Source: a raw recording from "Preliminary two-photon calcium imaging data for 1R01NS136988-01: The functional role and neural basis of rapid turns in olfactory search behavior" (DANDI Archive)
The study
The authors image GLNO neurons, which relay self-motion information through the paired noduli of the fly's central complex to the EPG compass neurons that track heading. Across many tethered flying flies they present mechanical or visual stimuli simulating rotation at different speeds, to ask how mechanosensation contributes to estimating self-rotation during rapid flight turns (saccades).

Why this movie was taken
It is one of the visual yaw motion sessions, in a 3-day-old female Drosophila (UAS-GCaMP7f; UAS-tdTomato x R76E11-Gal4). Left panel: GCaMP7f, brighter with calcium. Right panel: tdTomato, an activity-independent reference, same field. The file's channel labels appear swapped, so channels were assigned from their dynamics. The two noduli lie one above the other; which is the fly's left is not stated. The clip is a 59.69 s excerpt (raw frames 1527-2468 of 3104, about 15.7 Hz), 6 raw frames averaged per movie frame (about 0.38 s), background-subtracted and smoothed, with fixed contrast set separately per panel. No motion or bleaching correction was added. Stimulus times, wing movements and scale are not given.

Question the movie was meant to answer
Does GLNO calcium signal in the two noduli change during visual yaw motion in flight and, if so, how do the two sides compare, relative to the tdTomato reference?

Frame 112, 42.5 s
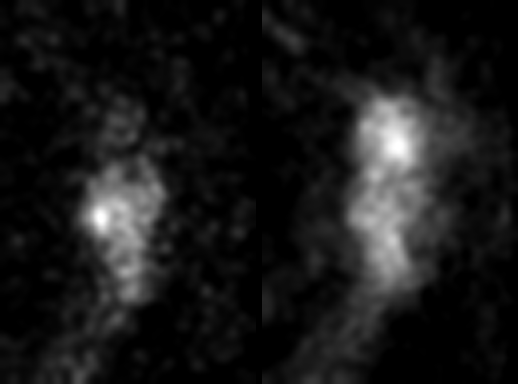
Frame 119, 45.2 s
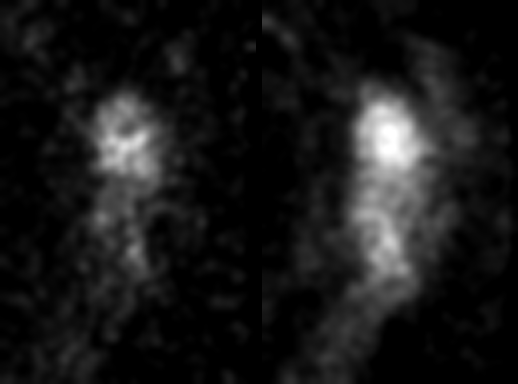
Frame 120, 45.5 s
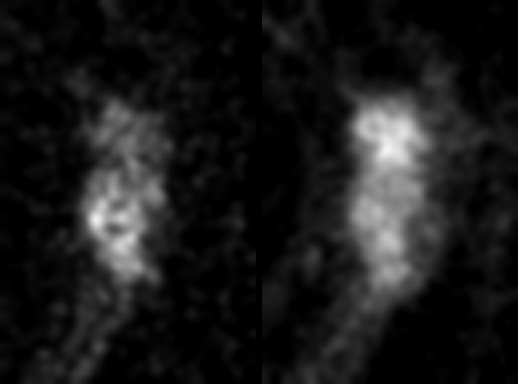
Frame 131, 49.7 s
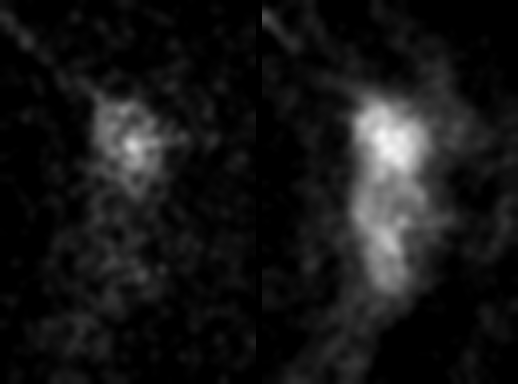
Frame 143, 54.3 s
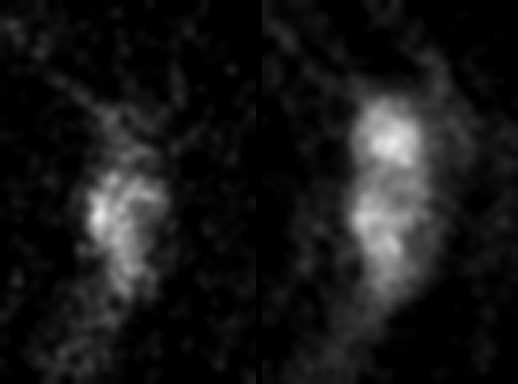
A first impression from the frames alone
A brief upper burst and immediate lower takeover, apparently shared with another fly at the same session time. Seen in frames: both noduli are weak near 44.8 s, the upper terminals are strong at 45.2 s, and by 45.5 s the lower leads, strengthening at 45.9 s. From the notes, not visible here: a similar burst occurs at the matching session time in another visual-yaw fly, and upper-minus-lower traces correlate across four such flies but not with a mechanically stimulated fly. Inference: even a sub-second reversal may be imposed by visual motion, so GLNO would carry fast visual rotation with the body fixed. A visually evoked turn attempt could also be shared across flies.

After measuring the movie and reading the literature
Brain side-switch mostly follows a repeating rhythm
A sub-second flash on one side of a fly's turn-sensing brain relay is real and has a weaker match at the same time in one of two other flies checked, but what all four visually tested flies share is a left-right rhythm of about 12.6 seconds, and such flashes are occasional and not shown to be caused by the stimulus.

The causal test cannot be run: stimulus velocity, wing stroke and raw-rate frames are missing. The following therefore concerns timing.

GLNO neurons feed the PEN neurons that shift the fly's compass (connectome). The first reader saw a sub-second upper flash, then a lower takeover, and suspected that visual motion imposed both.

The event is real. Upper GCaMP doubles in one 0.38 s frame (60 to 129) with the lower side near its floor; one frame later the lower side more than doubles (60 to 143), the largest step in the clip. tdTomato changes little. Averaging six raw frames could not invent opposite steps in two noduli, but it hides true onset latency.

The takeover belongs to a repeating pattern. All five visual recordings, from four flies, share a cycle of about 12.6 s. A late lobe lies on the expected side in 46 of 47 half-cycles, against 2 of 10 in the one mechanical recording. A common waveform explains 57% of variance (null mean 14%, p=0.0005), and waveforms fitted without a fly predict it at r 0.61-0.74, though best lags vary by up to 0.8 s. This takeover occurs 4.27 s into its half-cycle; 24 of 33 crossings fall at 4.15-4.8 s. I infer motion onset. Shifting recordings by whole cycles correlates just as well, so matching session time largely means matching phase.

The upper flash is not shown to be stimulus-imposed. Sub-30 has a weaker one within 0.05 s; sub-19 has only the lower decline. Thus one of two covering flies matches. The same fly's earlier recording has no reversal in four of four lower half-cycles. Across visual movies, brief reversals occur in 13 of 46 windows, and in 2 of 9 windows of the mechanical movie, a similar rate. Main and sub-30 share a from-quiet reversal in one of eight common windows, no excess over chance. Their residuals do not correlate (r 0.04). In its favour, brief events cluster mid-half-cycle (11 of 21 in 1.2 s, p=0.024). The sag preceding the lobe is an average feature, meeting criterion in 25 of 40 half-cycles. A turn attempt, rebound or small stimulus component all remain possible.

The nearest known result is opponent nodulus calcium in P-EN of walking flies (PMC5440168); locust CL2 cells show opposite yaw tuning (PMC10175609). What remains new is alternating GLNO calcium with a shared time course during visual yaw in flight, in four flies, from a limited search. Whether it is direct vision or shared optomotor steering is untested.

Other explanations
1. This particular burst imposed by visual motion (first reader). For: 0.05 s match with sub-30; with a looser criterion both sub-30 reversals (142.3, 154.9 s) fall among main's four reversal windows of eight (hand-computed chance about 0.21). Against: absent in sub-19; no residual correlation main-sub-30 after removing the cycle (max r 0.04); shifts by whole cycles correlate as well (0.63 at 0, 0.67 at +1, 0.75 at +2). About 20%.
2. Visually evoked or spontaneous turn attempt in the weaker-drive interval. For: variable across cycles and flies; same reversal rate in the mechanical fly. Wing data missing, untested. About 45%.
3. Rebound or opponent release as lower drive falls. For: brief reversals cluster mid-half-cycle (11 of 21 in 1.2 s, offset shuffle p=0.024). Against: 0 of 4 lower half-cycles in the same fly's earlier recording show a reversal, and sags commonly occur without one. About 25%.
4. Movement, focus, display or averaging artefact. Against: opposite steps in the two noduli, small tdTomato change, sub-pixel shifts. Below 2%.
5. For the alternation itself: a rhythm made by the fly rather than the protocol. Against: shared phase in 4 of 4 flies at zero session lag. Below 5%. A shared protocol acting through optomotor steering, not vision directly, is NOT excluded.

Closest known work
Nearest: PMC5440168 (Turner-Evans 2017; passages opened). P-EN, the downstream partner, shows 'flip-flopping' left/right nodulus calcium correlated with angular velocity. Same: opponent nodulus signal for rotation. Differs: P-EN, walking, darkness, self-generated turns.
- PMC10175609 (locust; passages opened): two nodulus-innervating CL2 cells tuned oppositely to left and right simulated yaw; suggests asymmetric GLNO/TN input.
- PMC9477501 (connectome; passages opened): GLNO inputs to PEN; anatomy.
- PMC7793622 (passages opened): LNa, another LAL-to-nodulus input, tuned to wind direction.
Left as new: alternating GLNO calcium with a shared time course during visual yaw in tethered flight (4 flies). Not found in the passages read; only partial reading and open-access coverage. The brief reversal adds no established finding.

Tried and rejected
- Artefact checks: registration, tdTomato, saturation, repeated frames. The main smallest frame difference is 7.3, so no duplicated frames.
- Averaging and excerpting: averaging 6 raw frames, smoothing and background subtraction cannot give opposite steps in two noduli at different frames, but they blur onset, so latency below 0.38 s and single-raw-frame timing are unknown. Excerpts limit which flies cover 142.5 s: the same fly's other clip ends at 89.1 s and sub-18's at 136.2 s, and sub-19's ends 1.1 s after the event. Session time assumes imaging starts at the same point of the protocol.
- Unique session-time sequence: not supported; sub-19/sub-18 keeps a marginal residual (0.36, 4% of lag windows).
- Pairwise phase-randomised test: 4 of 6 visual pairs p 0.007-0.033, 2 not significant (0.37, 0.57).
- Uniform-event null is too liberal and not used.
- My first report's hand count (42 of 43) is replaced by the scripted 46 of 47. Its claim of a sag in general is narrowed to 25 of 40.
- With period and phase freely searched, the mechanical fly reaches 0.75 of half-cycles (15 s period, few half-cycles), below 0.98. It is one fly under another protocol: a weak control.
- Not testable: panel velocity, wing stroke, shuffled stimulus order, raw rate.

